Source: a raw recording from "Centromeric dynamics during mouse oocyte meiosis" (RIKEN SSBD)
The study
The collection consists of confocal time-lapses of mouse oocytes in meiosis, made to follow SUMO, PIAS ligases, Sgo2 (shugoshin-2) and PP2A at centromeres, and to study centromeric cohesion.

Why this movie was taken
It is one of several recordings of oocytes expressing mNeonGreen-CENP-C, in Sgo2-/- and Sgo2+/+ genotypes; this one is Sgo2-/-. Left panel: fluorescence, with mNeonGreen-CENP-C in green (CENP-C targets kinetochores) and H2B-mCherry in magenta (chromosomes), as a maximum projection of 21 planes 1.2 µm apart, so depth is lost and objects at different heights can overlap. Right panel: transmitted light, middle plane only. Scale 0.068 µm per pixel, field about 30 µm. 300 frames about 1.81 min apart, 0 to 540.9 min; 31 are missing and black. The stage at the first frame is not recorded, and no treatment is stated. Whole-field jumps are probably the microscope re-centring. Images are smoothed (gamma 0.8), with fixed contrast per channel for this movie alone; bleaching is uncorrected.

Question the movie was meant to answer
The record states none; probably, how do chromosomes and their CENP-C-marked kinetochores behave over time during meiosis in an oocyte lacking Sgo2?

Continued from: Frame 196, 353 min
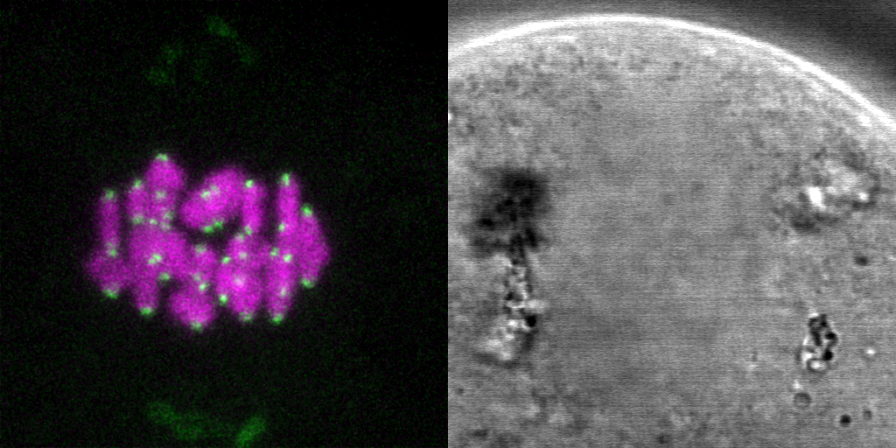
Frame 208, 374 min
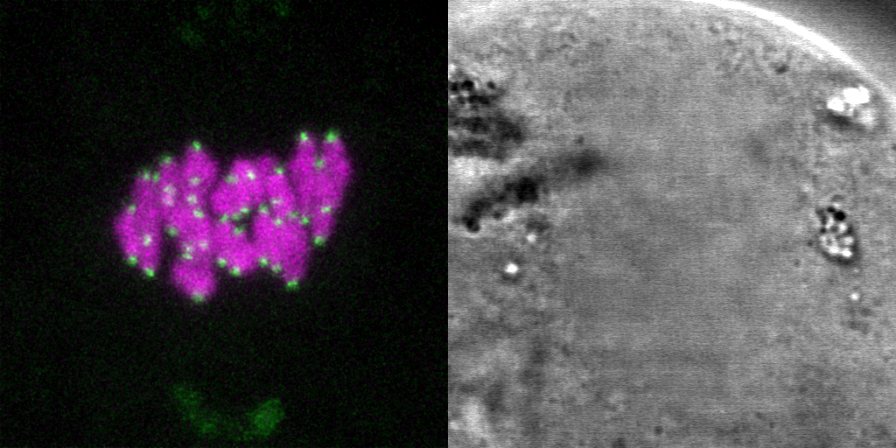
The bivalents come close to a level plate, then fall partly out of register, so balanced alignment remains temporary and the oocyte is still in prometaphase I. The belt shortens from about 12 µm at 356-364 min to 11 µm at 367-371. The rounded lower bivalent draws level with its neighbours, and three upper kinetochores at one edge align by 371. By 374 the outermost of these lags again and the rounded bivalent protrudes again. The suspected poles remain about 25-27 µm apart, although the upper patch is now near the field limit.

At the opposite edge, an outer bivalent slides almost 3 µm relative to the slim one beside it, mainly at 364-371 min. Their upper CENP-C foci briefly form a close doublet, then part with their chromatin bodies, so this is not sister release. Homologs stay joined.

Granule clusters flanking the spindle move about 4-6 µm toward the upper cortex past the bivalents, suggesting cytoplasmic flow or rotation.

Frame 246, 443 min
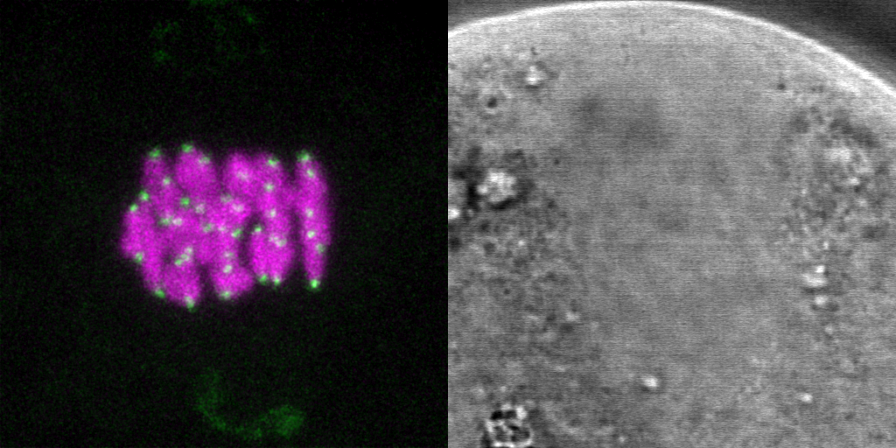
The bivalents repeatedly approach alignment without holding it, so the oocyte remains in late prometaphase I. By 385 min the belt is about 10 µm long, with its kinetochores in two fairly level rows. One slim bivalent then slides about 1 µm beyond its lower neighbours by 398 min and is level again by 420. By 432 min the central bivalents form two tiers, parted by a narrow gap. That gap is not anaphase: bodies in the lower tier keep CENP-C at both ends, and the tiers interlock again by 443. Similarly, the 9-10 µm file at one edge, with several CENP-C levels, is probably two staggered bivalents, not one being pulled apart.

The belt narrows from about 16 to 14 µm across while the suspected poles stay near 26 µm apart, perhaps through tighter bundling or a turn about the spindle axis. The outermost bivalent at the opposite edge holds its foci about 3.5 µm apart until at least 432 min, consistent with steady tension on linked homologs.

The spindle points pole-first at the cortex, but the chromosomes remain about 10 µm away. Sister release is still undecided.

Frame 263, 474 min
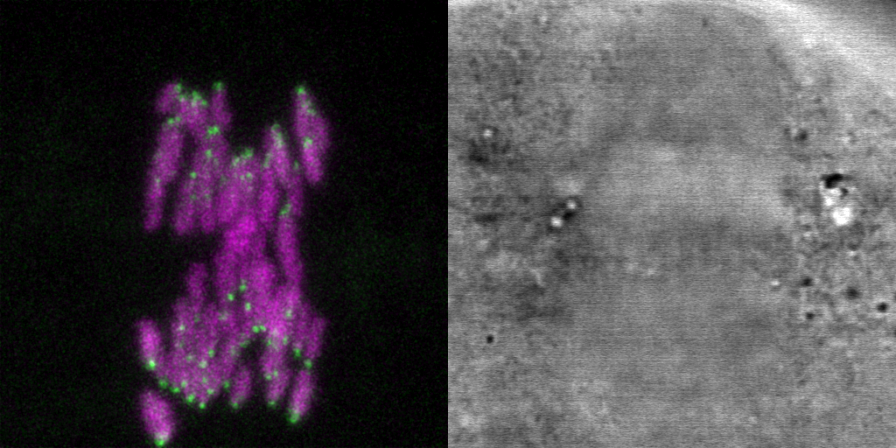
The oocyte enters anaphase I, and homologs are now moving to opposite poles. APC/C-activated separase has probably cleaved arm cohesin, the usual trigger. The belt stays 11-12 µm long through 465 min, then the outermost CENP-C foci lie about 14 µm apart at 467 min, 18 by 469 and nearly 25 by 474: about 2 µm per minute at first, then a little over 1. Many chromosomes now carry CENP-C at the pole-facing end and trail their arms toward the middle. Separation is uneven: a few lead at 469, while chromatin still bridges the two groups at 474, as late-separating homologs or overlapping arms.

Sister kinetochores become individually visible at onset. At 467 min about half of all CENP-C foci sit in tight, isolated pairs about 0.5 µm apart, as sisters of one homolog should. By 472-474 min such pairs have become scarce, down to the level expected for foci placed at random, and many foci lie singly. In two Sgo2+/+ oocytes recorded the same way, about half of the foci stay in tight pairs throughout anaphase I. The sisters here are probably losing their centromeric link within minutes of anaphase onset, as expected without Sgo2, although depth is lost in the projection.

The DNA-free patches fade by 469, perhaps dispersing at exit. The belt I called prometaphase was evidently ready for anaphase without a level plate.

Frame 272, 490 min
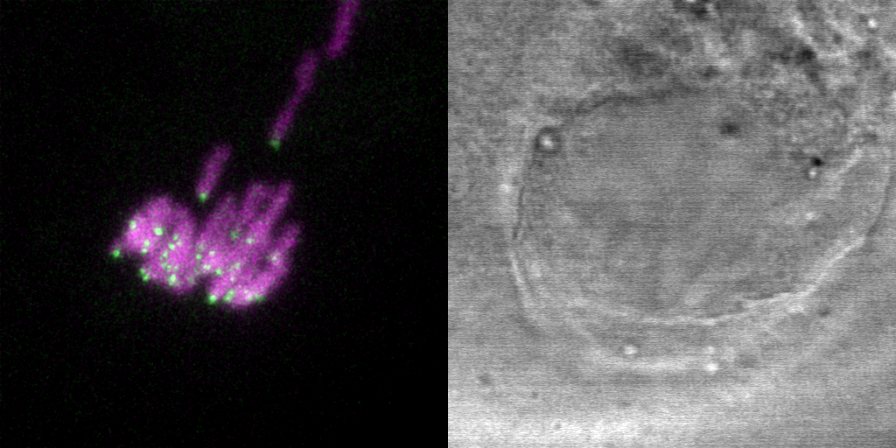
The oocyte is in late anaphase I, and the segregating chromosomes now look like single chromatids more than like dyads. The homolog sets keep separating at about 1 µm per minute, reaching roughly 29 µm between outermost CENP-C foci by 478 min. Most foci are spaced about 1 µm apart without a close partner, and slim rods carry one focus each: one laggard, about 4 by 1 µm, ends in a single focus. In Sgo2+/+ anaphase oocytes of the same collection, dyads keep a tight CENP-C pair at one end; a second Sgo2-/- oocyte shows the same loss of pairing as here. This fits cleavage of centromeric Rec8 together with arm cohesin, which was seen at anaphase onset in fixed oocytes without Sgo2 (PMC8629431), though cohesin itself is not imaged and one rod could hide two overlapping foci.

The broad chromatin connection thins to a narrow thread by 481 min. The dark line sharpening there between the sets is probably the spindle midzone or an ingressing membrane. By 488 min one set has gathered into a cluster about 12 by 8 µm. Its isolated laggard and trailing strand match those of the lower set, though the view jumps. It lies in a smooth compartment, probably a large forming polar body; if so, my cortical cue pointed to the wrong pole.

A slim chromosome with CENP-C facing this set lies across the compartment's apparent inner boundary, end to end with more chromatin beyond. Late-resolving homologs or lagging chromatids could explain this; it could hinder cytokinesis.

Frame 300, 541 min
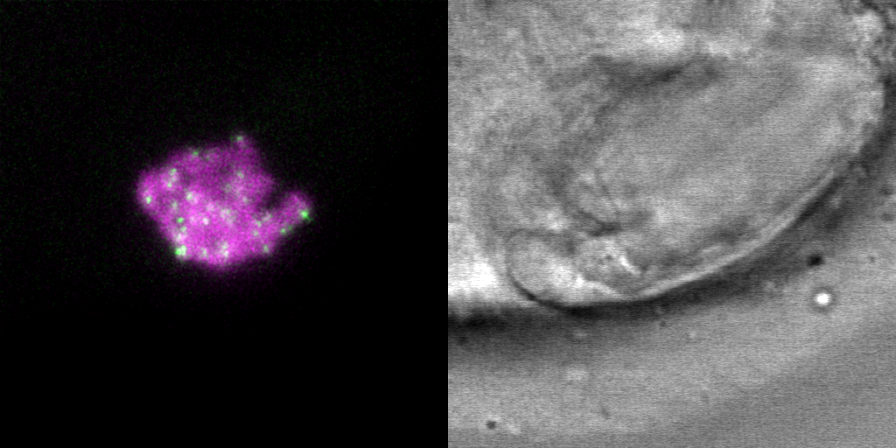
The oocyte has passed into telophase I, and the followed set gathers into one mass, probably inside the polar body. The first laggard rejoins by about 494 min. The two rods that lay end to end across the boundary part from each other between 490 and 494 min: the inner one, led by its single CENP-C focus, is drawn into the set by 499-507 min, while the outer one moves off toward the other side and leaves view. This late connection therefore resolves before the membrane closes on it. By about 510-516 min the set forms a crescent about 14 by 4 µm, following the compartment's outer cortex about 2 µm away, as if carried as far poleward as the membrane allows.

The compartment's membrane sharpens beside a deep cleft, so cytokinesis is probably well advanced, though abscission cannot be judged. By 532 the set looks broad, about 12 by 9 µm, with CENP-C no longer on one face. A turn toward face-on view could explain this, as could loss of spindle pull. Chromosome outlines merge without evident decondensation.

I can distinguish perhaps 25-30 CENP-C foci. The crowded Sgo2+/+ sets at this stage give similar numbers, so the count alone says little. Pairing says more: about a fifth of the foci here sit in isolated close pairs, as chance would give, against some 40% in Sgo2+/+ oocytes. In other work, sister kinetochores normally stay closely apposed until about the end of telophase I (PMC8629431), so their earlier dispersal here fits lost centromeric cohesion. No second plate is seen to confirm single chromatids.

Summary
In meiosis I, opposing microtubule forces act on linked homologs until separase cleaves arm cohesin. At 0 min this Sgo2-/- oocyte is already in prometaphase I: its compact bivalents are spread over about 20 µm, with CENP-C at opposite ends along one shared axis. From 2 min, probable pole regions flank them about 20-23 µm apart, so the spindle, inferred because microtubules are unlabelled, was probably bipolar from the start. It turns several times and carries the bivalents with it; they form files by 161 min. They gather to about 10 µm along the axis at 246 min, mostly real congression, then spread again as the spindle tilts. From about 297 to 463 min, bivalents repeatedly slip out of register and return, leaving a belt about 10-13 µm long but no lasting flat plate. Homologs begin separating between 465 and 467 min, and the outermost CENP-C foci are about 29 µm apart by 478 min. Sister kinetochores form tight pairs at 467 min, but these are largely gone by 472-474. Two slim rods joined end to end across the probable polar-body boundary part between 490 and 494 min, and by 541 min the followed set forms one mass, probably in a large polar body.

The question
The movie answers much of this. Bivalents stay linked, orient along the spindle and approach alignment without Sgo2 (0-463 min), and homologs then separate (467-488 min). The expected defect appears at anaphase I: about half of the CENP-C foci sit in isolated close pairs at 467 min, but under a fifth on average between 472 and 483 min, no more than chance would give. A second Sgo2-/- oocyte behaves the same way, whereas two Sgo2+/+ oocytes keep about half of their foci paired through anaphase I. Slim rods with one focus each look like single chromatids. This fits loss of centromeric cohesion at anaphase onset, with Rec8 disappearing from arms and centromeres together in fixed oocytes without Sgo2 (PMC8629431). Limits are the projection, the few oocytes, unlabelled cohesin, and the lack of a second plate. Earlier doublets were mostly neighbouring bivalents overlapping, so there is no sign of release before anaphase.

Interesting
1. DNA-free patches in the CENP-C channel flank the chromosomes, turn with them and fade by 469 min. An Sgo2+/+ oocyte shows them too, fading at its own anaphase, so they are not caused by losing Sgo2. They could be CENP-C reporter gathering at acentriolar poles, or nonspecific signal there. I am fairly confident of the pole location, but not of the identity. Co-imaging pericentrin and microtubules, with mNeonGreen-alone and unlabelled controls, would test this.

2. Anaphase begins from an uneven belt, after individual bivalents slip and recover. One Sgo2+/+ oocyte also divides from an uneven group, so this need not reflect Sgo2; yet other work found that oocytes without it bi-orient late and stretch their bivalents (PMC3816256). The slipping is clear, its cause is not. Tracking kinetochores in 3D in both genotypes, with Mad2 and cold-stable microtubule assays, would separate these.

3. Slim rods lag and stay joined end to end across the probable polar-body boundary until about 490 min, then part. Late-resolving homolog arms or lagging single chromatids could explain this, and could cause aneuploidy. I am moderately sure of the parting, though overlap in projection could mimic the join. Membrane and microtubule labels, a wider field and chromosome counts after division would test it.

